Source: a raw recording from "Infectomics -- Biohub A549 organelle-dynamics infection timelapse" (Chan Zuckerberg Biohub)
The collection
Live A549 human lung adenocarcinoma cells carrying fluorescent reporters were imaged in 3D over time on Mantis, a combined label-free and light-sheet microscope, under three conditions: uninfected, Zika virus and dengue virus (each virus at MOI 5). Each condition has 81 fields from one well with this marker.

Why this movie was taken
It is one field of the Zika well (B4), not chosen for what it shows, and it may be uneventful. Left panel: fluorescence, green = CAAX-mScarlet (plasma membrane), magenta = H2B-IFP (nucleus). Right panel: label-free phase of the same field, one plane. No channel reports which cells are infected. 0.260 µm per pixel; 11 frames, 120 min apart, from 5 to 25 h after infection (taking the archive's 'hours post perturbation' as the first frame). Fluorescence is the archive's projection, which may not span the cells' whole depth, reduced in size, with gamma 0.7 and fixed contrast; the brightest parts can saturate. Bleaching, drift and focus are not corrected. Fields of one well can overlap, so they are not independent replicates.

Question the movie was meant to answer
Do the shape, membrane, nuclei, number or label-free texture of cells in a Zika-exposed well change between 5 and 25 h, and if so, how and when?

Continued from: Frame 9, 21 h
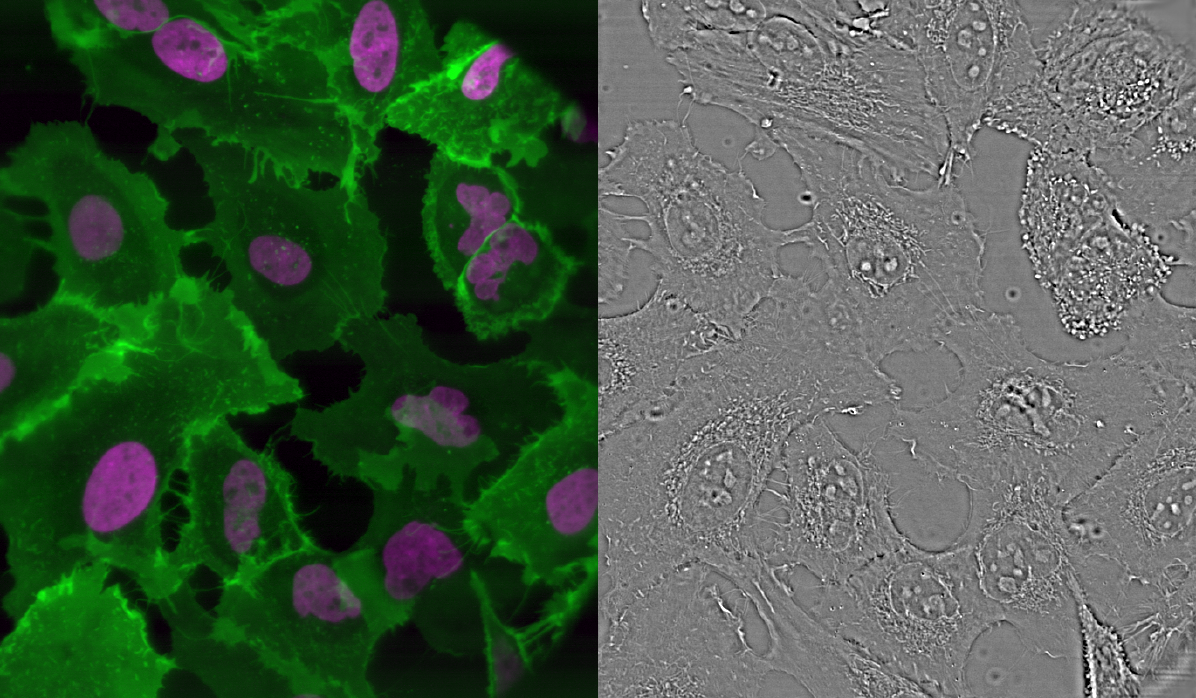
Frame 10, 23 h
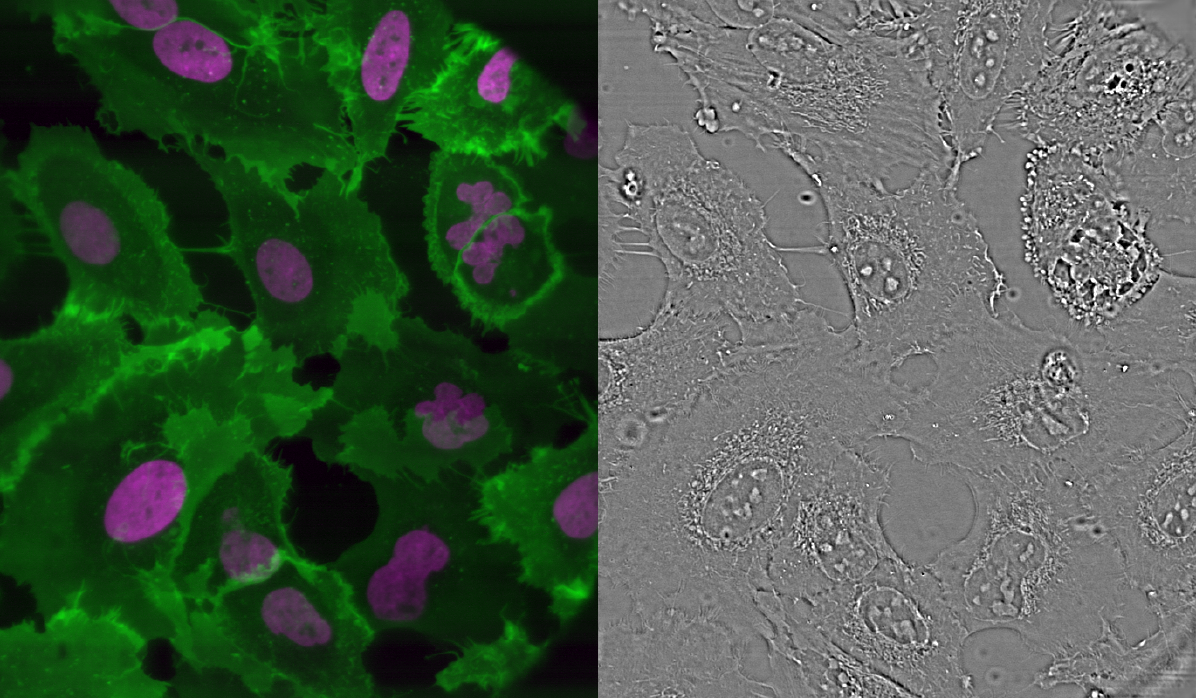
The abnormal-nucleus cells are becoming more disturbed while most neighbours keep crawling normally. In the upper-right pair, phase now shows coarse, angular, high-contrast patches confined to the lower partner, perhaps vacuoles or surface folds. Its lobed H2B meets its sister's along the membrane border, which remains continuous, so the clusters probably abut or overlap rather than belong to one multinucleate cell. The outline has not collapsed, so death is not shown. The upper-right neighbour, with a single nucleus, also gains dark, round bodies among coarse granules, so this stressed look is not restricted to cells with fragmented nuclei.

One 11 h daughter's nucleus is more deeply divided into lobes, and a round refractile body, like the one beside it at 17 and 19 h, again stands out at its margin; the other's has become bean-shaped. The upper partner of the lower pair has a more compact nucleus with a small H2B bud, while the large left cell has closed the threaded gap by spreading against it.

In other work, Zika can fill cells with ER-derived vacuoles (PMC9555206) and cluster replication membranes on one side of the A549 nucleus (PMC13288479). The timing is compatible, but these nuclear defects probably began at or before division, and smooth nuclei persist nearby.

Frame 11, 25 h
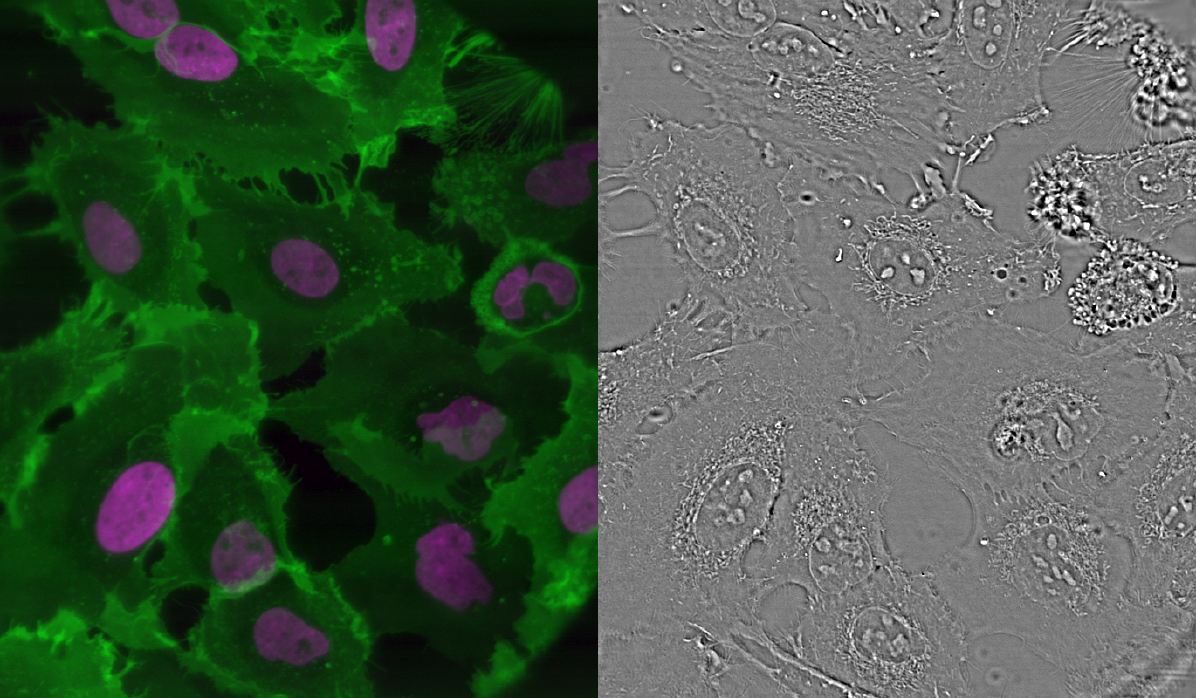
The severely misshapen cells at the upper right are contracting, while most neighbours stay spread. The pair is now replaced by one compact, granular cell with curved, lobed H2B. It holds about half the pair's earlier H2B, so it is probably one sister, and the other has left view or detached rather than been packed into the same outline. Coarse dark patches persist along its rim, so vacuoles or folds have not resolved. Nearby, the upper-right cell that carried dark, vacuole-like bodies has left a fan of retraction fibres leading to a blebbing mass at the edge, probably its body. A cell from the right edge has entered with an intact nucleus and a blebbing front. Early apoptosis is possible, but earlier compaction reversed and the H2B is not clearly pyknotic.

The central cell has spread toward its neighbours, with membrane puncta, probably endosomes, beside its nucleus. One 11 h daughter's lobes are drawing together, with a coarse granular mass now on the opposite side of the nucleus, and the bud on the lower pair's upper nucleus is no longer visible, so nuclear shape remains dynamic.

By 25 h, contraction and persistent nuclear defects are evident, but not widespread death. Uninfected fields of the same experiment also contain multilobed nuclei, so these are not a Zika signature, and without an infection marker no cell's contraction can be assigned to the virus.

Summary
These A549 cells keep a spread, motile form by continually extending lamellae, gripping the substrate and releasing their rear. CAAX-mScarlet shows this as shifting ruffles, contacts and retraction fibres, and H2B-IFP shows chromatin carried along as cells move, divide and deform. From 5 to 9 h they mainly crawled; a blebbing pair at the upper edge, perhaps just divided, respread by 7 h, one cell probably carried a micronucleus and another had a lobed nucleus. By 11 h a central cell had probably divided into two cells with lobed or notched nuclei. By 15 h both early abnormal cells had apparently divided into compact pairs with irregular nuclei, and blebbing was prominent in the upper-right pair. Once each pair had spread, its sisters held nearly equal H2B that together came close to or matched the mother's, which supports division without gross loss or unequal sharing of chromatin. Mitosis itself always fell between frames. The lower pair respread from 17 h, and by 25 h its nuclei were rounder. The upper-right pair stayed pressed together across a membrane border from 17 to 23 h; by 25 h one compact cell with about half their H2B remained. Meanwhile, surviving and incoming cells spread and closed many gaps. No death was confirmed in this field.

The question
The movie answers this partly: it shows change, but not its cause. Shape and membrane organisation change throughout, with compaction and blebbing at 15 h, broad spreading by 21 h and renewed contraction at the right by 25 h. Cells covered about two thirds of the field at 5 h and nine tenths at 21 to 25 h, and uninfected fields filled in too. Nuclei become conspicuously irregular from 11 h, mostly after probable divisions, although two abnormalities predate 11 h. Three uninfected fields of the same experiment also contain multilobed nuclei, apparently formed around mitosis in one, and a chromatin bridge, so such defects arise in this line without virus. Nuclear number rises slightly at most, and cells cross the field edge, so growth cannot be measured. Phase granules stand out more around nuclei late on, but mainly because the outer cytoplasm became smoother as cells flattened; contrast beside the nuclei did not rise. Two other Zika fields contain a cell with condensed, fragmented H2B, by 19 and 25 h, and I saw none in the three uninfected fields, but one of those Zika fields overlaps this one and so few cells cannot establish a rate. Without an infection marker, no change here can be assigned to Zika.

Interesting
1. Granular material lies beside one 11 h daughter's indented nucleus, with a refractile body in the recess at 15 h and at its margin later. A similar mass already lay beside its mother from 5 to 9 h, earlier than Zika factories form in Vero cells (from about 12 h, PMC5915449), so an inherited lysosomal or autophagic mass or engulfed debris is likelier than a new viral compartment. Zika does cluster replication membranes on one side of the A549 nucleus by 24 h (PMC13288479), so that remains possible later. Continuity through mitosis was not seen. Stain for NS3 or dsRNA, LAMP1, lamin and γ-tubulin in infected and uninfected cells.

2. Cells with early nuclear defects probably produced sisters with misshapen nuclei but nearly equal H2B, and the lower pair's nuclei became rounder while the 11 h daughters stayed misshapen. Faulty envelope assembly around dispersed chromosomes may matter more than gross chromosome imbalance; the loss or gain of a few chromosomes would be missed. Confidence is moderate. Image every few minutes with a lamina reporter and count chromosomes by FISH.

3. Blebbing or compact cells can respread, as the upper-left cell apparently did between 15 and 19 h. This suggests reversible contractility rather than committed apoptosis, with moderate confidence because tracking is sparse. Combine faster imaging with a caspase-3 reporter and ROCK inhibition.

